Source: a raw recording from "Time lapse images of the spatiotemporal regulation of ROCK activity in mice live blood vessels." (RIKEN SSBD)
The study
Subcutaneous arterioles of living mice were imaged by two-photon microscopy before and after focal laser ablation, with FRET biosensors (ROCK, ERK or PKA) or a smooth-muscle calcium sensor. Some mice received fasudil, hexamethonium, atropine or PBS.

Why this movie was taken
It is one of several recordings from the hexamethonium group (ganglionic nicotinic receptor blocker, presumably given beforehand; dose unknown), in a collection that also includes control, atropine and fasudil recordings. Single panel, one optical plane. Grey is the sum of two emission channels, probably a widely expressed FRET biosensor; it shows structure, not enzyme activity, and is not specific to smooth muscle. Field 186 x 74 µm, 0.290 µm/pixel; 108 frames, 1.26 s apart, 0 to 136 s. Frames 1-25 are baseline; 26-33 are black (no images). Ablation is inferred to fall in this pause; imaging resumes at frame 34 (42 s). The saved target is 46% across, 71% down. Each frame averages two raw frames, smoothed, without motion or focus correction, so shifts may be stage or focus drift. Oblique streaks in the lumen are probably moving blood cells.

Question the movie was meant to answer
In a hexamethonium-treated mouse, does the arteriole differ before and after focal ablation, and if so where, how and for how long?

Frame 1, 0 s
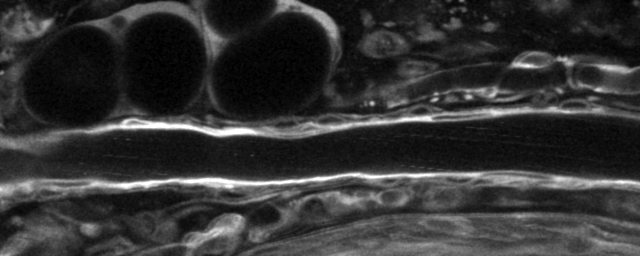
This is a living subcutaneous arteriole, cut lengthwise by the optical plane. Its wall consists of an endothelial lining wrapped by smooth muscle, and the tone of that muscle sets the bore and so the flow. Smooth muscle contracts when calcium activates myosin light chain kinase, while ROCK sustains force by inhibiting myosin phosphatase; sympathetic nerves, endothelial signals and pressure all adjust this balance. Hexamethonium blocks nicotinic transmission in autonomic ganglia, so it should remove centrally driven sympathetic outflow and any reflex relayed through ganglia. Local nerve endings, endothelium and muscle can still respond. The planned injury, aimed at the wall on the side away from the fat cells, therefore tests whether a response persists without that relay.

At this baseline moment the arteriole is open and apparently perfused: faint oblique streaks in the dark lumen are probably moving blood cells, and both walls are continuous, with no visible injury. The lumen measures roughly 12 µm near the target and 17–18 µm further along, where no adipocyte lies against it. The large lipid-filled adipocytes may press the wall inward there, although local tone or an off-centre plane could also explain the narrowing. One frame cannot show whether tone is steady, and brightness here does not report ROCK activity.

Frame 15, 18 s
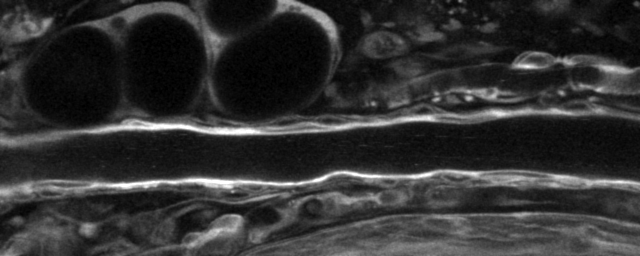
The arteriole holds its tone and stays perfused through this stretch of baseline, with no sustained constriction or dilation along the segment. The wider part keeps its bore of about 16–17 µm, and moving streaks recur in the lumen. At 3 s a row of seven evenly spaced bright spots crosses it, probably one bright cell caught on successive scan lines. In another mouse with a widely expressed reporter, platelets and leukocytes shone while red cells were almost dark (PMC8037568), so the streaks are probably the former. The spots lie about 7 µm apart, and a line can take at most about 2.5 ms, so this cell travelled at roughly 3 mm/s or faster. The streaks all tilt the same way; if scanning runs from the adipocyte wall to the opposite wall, blood flows from the adipocyte side past the target toward the far side. With ganglionic transmission presumably blocked, muscle tone here would rest mainly on pressure, local signals and any remaining nerve-terminal release, though the movie cannot separate these.

Near the target, the wall away from the fat flickers by less than about 1 µm from frame to frame without settling into a new shape. Pulsation or small plane shifts would do this, so a response to injury needs to exceed it or spread along the vessel.

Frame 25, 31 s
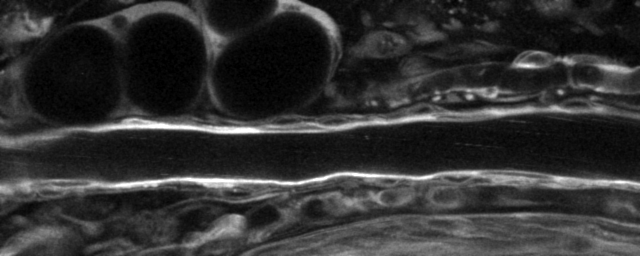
The arteriole reaches the end of its baseline still open, perfused and at steady tone, so its smooth muscle is probably holding a near-constant balance between myosin phosphorylation and dephosphorylation. The bore stays near 13 µm beside the adipocytes and about 16 µm further along, with no trend towards constriction or dilation. Streaks keep recurring in the lumen, including one long, thin track at 27 s, probably from a passing blood cell. It tilts the same way as the streak at 3 s and advances about 6 µm per scan line, which again implies flow of at least 2–3 mm/s in an unchanged direction.

The wall away from the fat briefly looks more wavy at 20 s and flattens again within a few seconds, while cells just outside it change sharpness. Pulsation or small plane shifts fit this reversible change of about 1 µm better than a muscle contraction. This is the last view before the imaging pause, and both walls remain intact at and around the target, so any lasting break or narrowing seen afterwards would be new.

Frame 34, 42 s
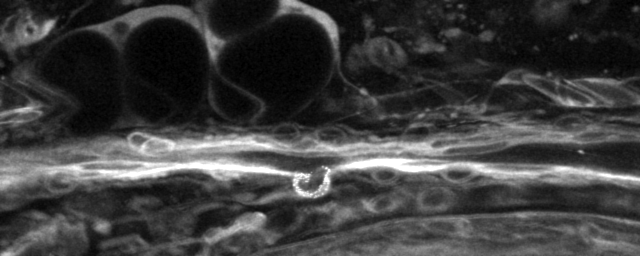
The arteriole is now injured at the target and appears strongly constricted. The wall away from the fat is broken by a speckled, cup-shaped lesion about 10 µm across, probably laser-damaged cell material around a cavity, too early to be called a clot. Both walls have moved inward: the bore is about 3–4 µm near the wound, barely resolvable alongside the adipocytes and roughly 6 µm in the formerly wider part.

The spread well beyond the lesion suggests smooth muscle contraction rather than local collapse. Injury probably raises muscle calcium through membrane damage, released ATP or local nerve release, with electrical coupling carrying it along the wall; ROCK may help sustain force. If hexamethonium is effective, no ganglionic relay was needed. Onset and spread fell within the pause.

The adipocytes and outer cells also show different profiles, so a plane shift or tissue displacement may exaggerate the narrowing and wall thickening. No clear flow streaks remain, but one frame cannot establish arrest.

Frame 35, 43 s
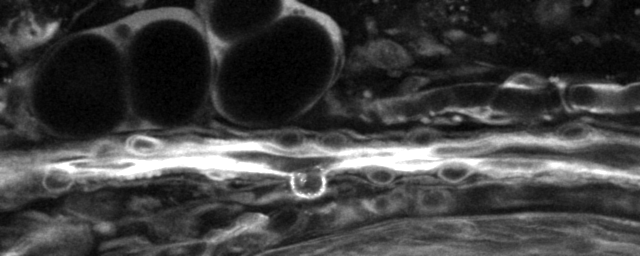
The arteriole's constriction is real and seems to be deepening. The adipocytes have regained smooth, rounded outlines and the outer cells look sharper, so the distortion at 42 s was probably brief tissue displacement or a plane shift. Yet the lumen has not reopened. In the formerly wider part its clear bore falls from about 6 to 3 µm. A gap of roughly 3 µm persists beside the wound, and the walls nearly meet on either side. The settling plane may account for some of this one-frame change, but not the whole length of narrowing.

Smooth muscle is probably still shortening around the vessel, pushing the lining inward and thickening the wall. The brighter wall fits tissue packed into the plane, and says nothing about ROCK activity. Such a narrow lumen should sharply raise resistance, although flow cannot be judged here.

The lesion changes from a speckled cup to a fuller, less granular rim of similar width, probably damaged material around a cavity, with no identifiable plug.

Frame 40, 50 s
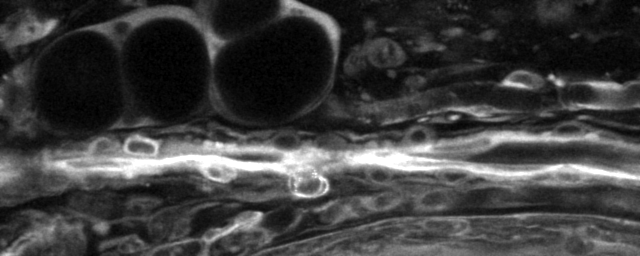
The arteriole's response now splits by distance from the wound: the injured part stays shut while the part further along begins to reopen. That distant lumen first narrows to its tightest, almost obliterated, at about 46 s. Then it widens steadily to roughly 6 µm by 50 s, starting about 50 µm from the lesion and still well short of its 16 µm baseline. The walls bounding it thin as they separate, as expected if smooth muscle there is relaxing and pressure is stretching it again. Calcium may be falling first where the injury signal is weakest. Outer cells change profile too, so a plane shift could contribute, but it explains a progressive, local opening less well.

Beside the wound, hazy bright material replaces the small gap from 46–47 s. This is probably inward-pressed wall, damaged cells or early platelet or blood-cell accumulation, which this signal cannot distinguish. The lesion's rim stays about 10 µm wide, and the lumen beside the adipocytes remains closed.

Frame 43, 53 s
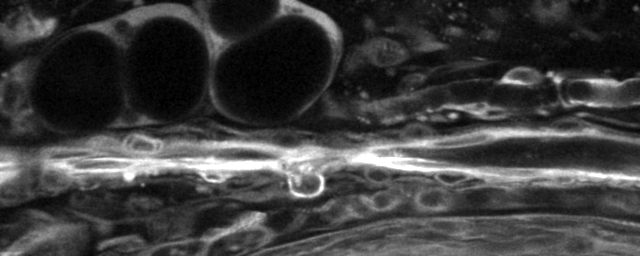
The far part of the arteriole keeps relaxing, and the relaxation is moving back toward the injury. Its lumen widens from about 6–6.5 µm to 8.5–9 µm, just over half its baseline, while the tapered end of the opening advances from about 50 to 35–40 µm from the lesion. The side away from the fat loses its inward bulge by 51 s and runs straighter, as expected if pressure is stretching slackening muscle and smoothing a wall that constriction had folded. Calcium and myosin phosphorylation are probably falling there first. Faint specks in the reopened lumen may be blood cells, but they do not establish flow.

The wound stays shut, with granular material across its neck. The lesion's rim becomes smoother but remains about 10 µm wide, so the damage is not visibly spreading. Beside the adipocytes, thin dark slits lie between bright layers, either early separation or a folded lining. Nearby cells change profile there, so a plane shift could produce this, and I would not call it reopening yet.

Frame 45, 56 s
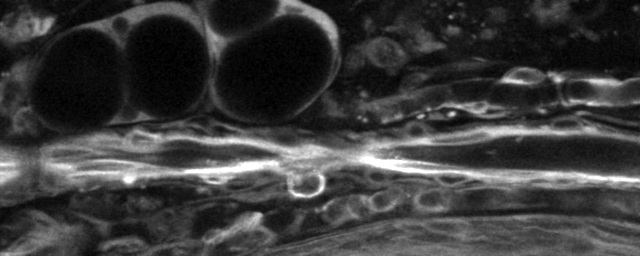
The arteriole is now relaxing on both sides of the wound, leaving it pinched mainly at the injured segment. Beside the adipocytes, the dark slit of about 2 µm changes little until 55 s, then opens to roughly 5–6 µm by 56 s. Both walls move outward while the adipocytes hardly shift, so the slits I hedged about at 53 s were probably early lumen opening, although a small plane shift may exaggerate the jump. Smooth muscle force has probably fallen enough for pressure to part the folded lining.

This new pocket is widest about 35 µm from the lesion but still layered and narrow farther away, which weakens my idea that recovery simply follows distance. On the other side, the lumen reaches about 9–10 µm and its tapered tip advances to roughly 25 µm from the lesion. A speck there, probably a blood cell, shifts about 6 µm toward the wound between 54 and 55 s. This suggests that the widening far lumen draws blood in from its open end rather than through the wound. Granular material still fills the wound's neck, perhaps contracted or damaged wall with some plug.

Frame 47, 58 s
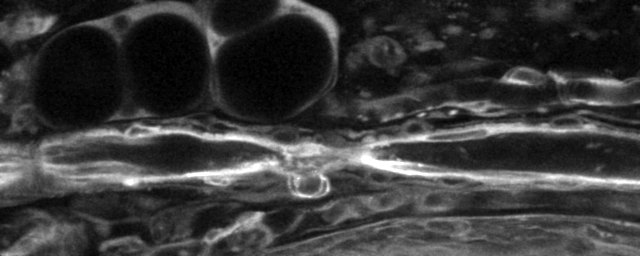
The arteriole beside the adipocytes is relaxing quickly, so the opening hedged at 56 s now looks like real dilation. Its pocket widens from about 5–6 to 7.5 and then 10 µm, against a 13 µm baseline, while the adipocytes keep their shape. Smooth muscle force is probably falling there, letting pressure unfold the lining. The stretch farther from the wound is still layered, but those layers are parting too. On the other side the lumen widens more slowly, to about 10–11 µm, and its tip rounds and advances to within about 20 µm of the lesion.

The closed segment has therefore shortened to roughly 25–30 µm around the wound. Granular material still fills its neck, and contracted wall, debris or plug remain possible. Irregular specks in the far lumen, probably blood cells, seem to shift only a few micrometres toward the wound between 57 and 58 s. If they are the same cells, blood is slowly filling a blind pocket rather than flowing through. The lesion's rim looks doubled, perhaps from motion within the averaged frames.

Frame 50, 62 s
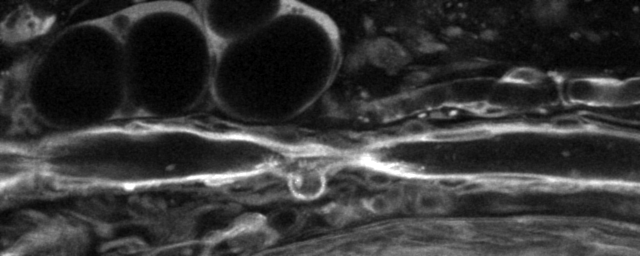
The arteriole's relaxation continues along the adipocyte side, but the pinch at the wound holds. The pocket there widens from about 10 to 12 µm, close to its 13 µm baseline. Farther from the lesion, its layered lining parts and thins, as expected if pressure is unfolding a lining once gathered by contracted muscle. A second waist persists about 80 µm from the wound, with a hairline dark gap from 61 s, probably a segment that is slower to relax. Changing profiles in nearby cells mean a plane shift may exaggerate this opening.

On the other side, recovery has nearly stalled: the bore stays near 11 µm and its tip remains about 20 µm from the lesion. Granular material becomes clearer along the injured-side wall near that tip, possibly platelets, blood cells or wall debris. The closed segment remains roughly 25–30 µm long, so local contraction or obstruction persists without visible through-flow. The lesion's rim is single again by 61 s, supporting motion as the cause of its doubling.

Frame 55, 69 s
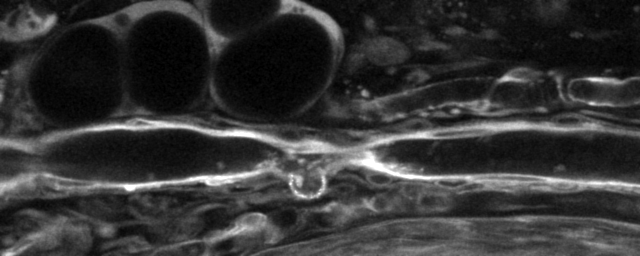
The arteriole keeps relaxing away from the wound while the injured segment stays pinched. Beside the adipocytes the bore reaches about 13 µm, its baseline. The second waist, 80 µm from the lesion, changes little until 67 s, then its hairline gap becomes a hazy opening of several micrometres. A small plane shift occurs at 69 s, but a similar outer-cell profile at 64 s came with a narrower gap, so slow-to-relax muscle probably is yielding to pressure. On the other side, the bore gains only about 1 µm and its tip stays about 20 µm from the lesion.

A speck in the adipocyte-side lumen, probably a blood cell, creeps roughly 11 µm toward the wound between 62 and 67 s. At about 2 µm/s, it fits slow filling of an enlarging pocket, or a small leak through the neck, rather than normal perfusion.

The closed segment remains 25–30 µm long, held by contraction, damaged material, plug or a mixture. The lesion's rim looks beaded at 69 s, too brief to call breakdown.

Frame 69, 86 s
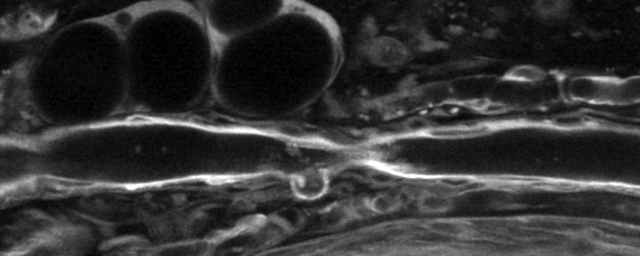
The arteriole is now reopening at the wound itself. Dark lumen extends from the adipocyte side across the mouth of the lesion, first as a strip by 78 s and wider by 86 s. The closed waist is now only about 15 µm long and lies just beyond the lesion on the far side, rather than around it. It is a smooth band continuous with both walls, so still-contracted muscle next to the damage, or a folded wall, fits better than a granular plug. ROCK could be sustaining that force, but this signal cannot show it.

The two sides now differ. Beside the adipocytes, the bore about 45 µm from the lesion reaches 16 µm, above its baseline of about 14.5, while the far bore gains another 1–2 µm, nearing 14 but still short of its original 17. Pressure held up by the waist may be stretching the supply side, provided the blood arrives from there. Specks in that lumen at 82–85 s, probably blood cells each recorded twice in an averaged frame, move toward the wound at about 10 µm/s. That is faster than before, and more than a slowly widening pocket needs, so some blood is probably leaking out at the wound or waist.

Granular material on the injured-side wall thins, while a 3–4 µm cluster becomes distinct on the opposite wall from about 75 s, possibly adherent platelets or debris. The lesion's rim stays about 10 µm wide, its beading gone by 71 s.

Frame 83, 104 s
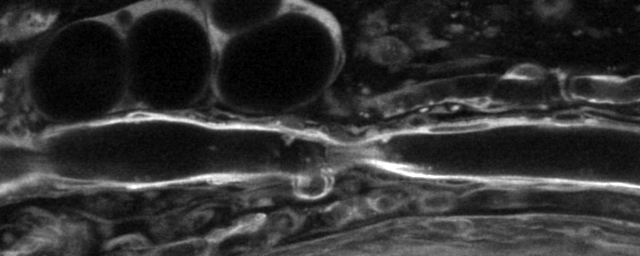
The arteriole's two sides are settling at different bores, with the short waist just beyond the lesion between them. Beside the adipocytes the lumen keeps widening past its baseline, from about 16 to 17.5 µm at 45 µm from the lesion, against 14.5 before injury, and it pushes the adipocyte beside it outward by 1–2 µm relative to its original position. The far bore creeps up to about 14.5 µm, still below its original 17. Relaxed muscle stretched by pressure behind a partial block, with lower pressure beyond it, would produce this asymmetry, though dilator signals from the injured wall are also possible. The waist is still about 15 µm long, and by 104 s grey haze lies between its walls instead of one bright band. Muscle here may be yielding, or a small plane shift may contribute, but no dark channel crosses it.

Blood reaches the wound only slowly. A pale ring about 6–7 µm across, probably a leukocyte, drifts toward it at about 11 µm/s between 98 and 102 s and is gone by 104 s, its fate unseen. That is under 1% of the speed suggested by the baseline streaks, so the waist still throttles flow, yet something must be escaping.

Loose specks lie between the lesion and the opposite wall until 95 s, then become sparse, although a few reappear at 104 s. The cluster on that wall stays attached and becomes pronged without clearly growing, as adherent platelets or debris might. No occluding plug has built up, and the lesion's rim remains about 10 µm wide.

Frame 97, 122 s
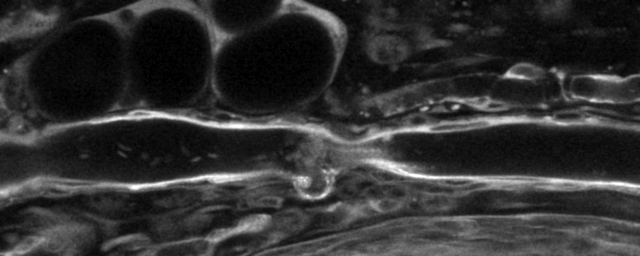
The arteriole appears to be starting to plug its wound. Grey granular material spreads over the lesion's mouth from about 108–111 s, beginning against the waist and building back toward the adipocyte side. It reaches the opposite wall as ragged strands by 113 s and becomes denser through 122 s, filling some 10 µm of lumen that was dark at 104 s. Exposed collagen and damaged cells probably capture and activate platelets here. The cluster on the opposite wall loses its separate outline as this material spreads.

The supply comes from the adipocyte side, which probably also fed the vessel before injury. Specks of 2–3 µm multiply there from 107 s, peak near 110 s and keep recurring, and a bright one moves toward the wound at about 16 µm/s around 116 s. The far lumen stays almost empty. Their size suits platelets, which a widely expressed reporter can label while leaving red cells almost dark (PMC8037568). Steady arrival with nothing emerging beyond suggests that the wound and waist hold back the labelled cells while some fluid escapes.

The adipocyte-side lumen keeps distending, to nearly 19 µm at its widest against a baseline of about 14.5, while the far bore stays near 15 µm, below its original 17. Pressure behind the narrowing probably stretches the relaxed wall. The narrowest part of the waist does not open further, weakening my suggestion that it was yielding. A small plane shift may add haze, but not this progressive filling.

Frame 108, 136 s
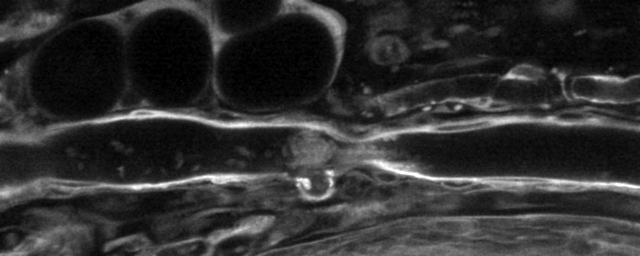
The arteriole is packing material into a denser plug at its wound while the supply side stays distended. The loose granular mass becomes lobed, with a dark gap separating it from the waist at 127–130 s. The gap then fills, and by 136 s the mass is a rounded, smoother-edged body about 13 µm long and 10 µm across, nearly spanning the lumen. Platelets probably adhere and pull together here, perhaps with fibrin, although this signal identifies neither. Specks, some clumped at 133 s, keep arriving from the adipocyte side at roughly 9 µm/s, so the seal probably still leaks. A thin dark gap also remains between the mass and the lesion's cup.

The adipocyte-side bore reaches about 19 µm at its widest, some 30% above baseline, while the far bore levels off near 15 µm, about 10% below, and the hazy waist persists. Pressure held up by the waist and plug probably explains the difference better than muscle tone alone. In this hexamethonium-treated mouse, widespread constriction therefore largely reversed within about a minute of imaging resuming, while focal narrowing outlasted the recording. Whether hexamethonium shortened the response requires comparison with enough control recordings.

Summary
An arteriole's smooth muscle sets its bore: calcium starts contraction and ROCK can sustain it, while pressure, endothelium and nerves adjust tone. From 0 to 31 s this vessel held a steady bore of 12–13 µm near the target and 16–17 µm farther along, with streaks from blood cells moving at roughly 3 mm/s or faster, probably from the adipocyte side. When imaging resumed at 42 s, the wall carried a lesion about 10 µm across, and the vessel was constricted along the visible length, nearly closed at 43–46 s. Relaxation began on the far side by 50 s and beside the adipocytes at about 56 s, probably as muscle force fell and pressure reopened the lumen. By 86 s a waist of about 15 µm remained just beyond the lesion. The adipocyte side then widened past its baseline, from 14.5 to 19 µm at its widest by 136 s, while the far side levelled off near 15 µm against an original 17. Labelled cells crept toward the wound at about 10 µm/s, and from about 110 s granular material gathered there, forming a rounded mass nearly spanning the lumen, probably a platelet-rich plug. Enzyme activity, calcium, pressure and cell identity were not measured.

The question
Partly answered. The arteriole clearly differs after ablation: compare 0 s with 43 s, when narrowing extends well beyond the lesion. Widespread constriction largely reverses by 69–86 s, roughly 30–45 s after imaging resumes. The result is not a return to the starting state: at 136 s the adipocyte side is up to 30% wider than baseline and the far side about 10% narrower. The lesion and the hazy waist last to the end, joined by a plug from about 110 s, so the duration of focal change is only a minimum. Onset is hidden in the pause, and plane shifts limit small measurements. If hexamethonium was effective, ganglionic relay was not required for constriction. Two control vessels from this collection also constricted widely and reopened, one about 20 s after imaging resumed and the other over about 20–60 s depending on position. This vessel shows no obvious departure from them, but so few recordings cannot settle whether the drug changed strength or duration.

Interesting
1. The lasting waist lies beside the lesion, on the far side only (86 s), and the two sides diverge around it: the adipocyte side overshoots its baseline and the far side stays narrow. A partial block with pressure held up behind it would explain this, if blood comes from the adipocyte side; local dilator signals could also contribute. Confidence is high for the asymmetry, low for what holds the waist closed. Z-stacks with a muscle calcium sensor and a plasma dye, with and without fasudil, would help separate these.

2. The plug grows only after the vessel relaxes, while specks arrive from the adipocyte side at roughly 10 µm/s, under 1% of the speed implied by baseline streaks, and the far lumen stays nearly empty (136 s). Constriction may limit platelet delivery until a slow leak returns from one side. I am fairly confident of the sequence, but not of the causal link. Labelled platelets, fibrin and plasma dye, with platelet depletion, would test it.

3. Rounded cell profiles stand out along the wall during constriction (43 s) and are mostly flattened or gone by 86 s. Shortening may make wall cells or their nuclei bulge, though a plane change could expose them. Confidence is moderate to low. Nuclear and cell-type labels in rapid volumes would test this, using constriction induced without injury.

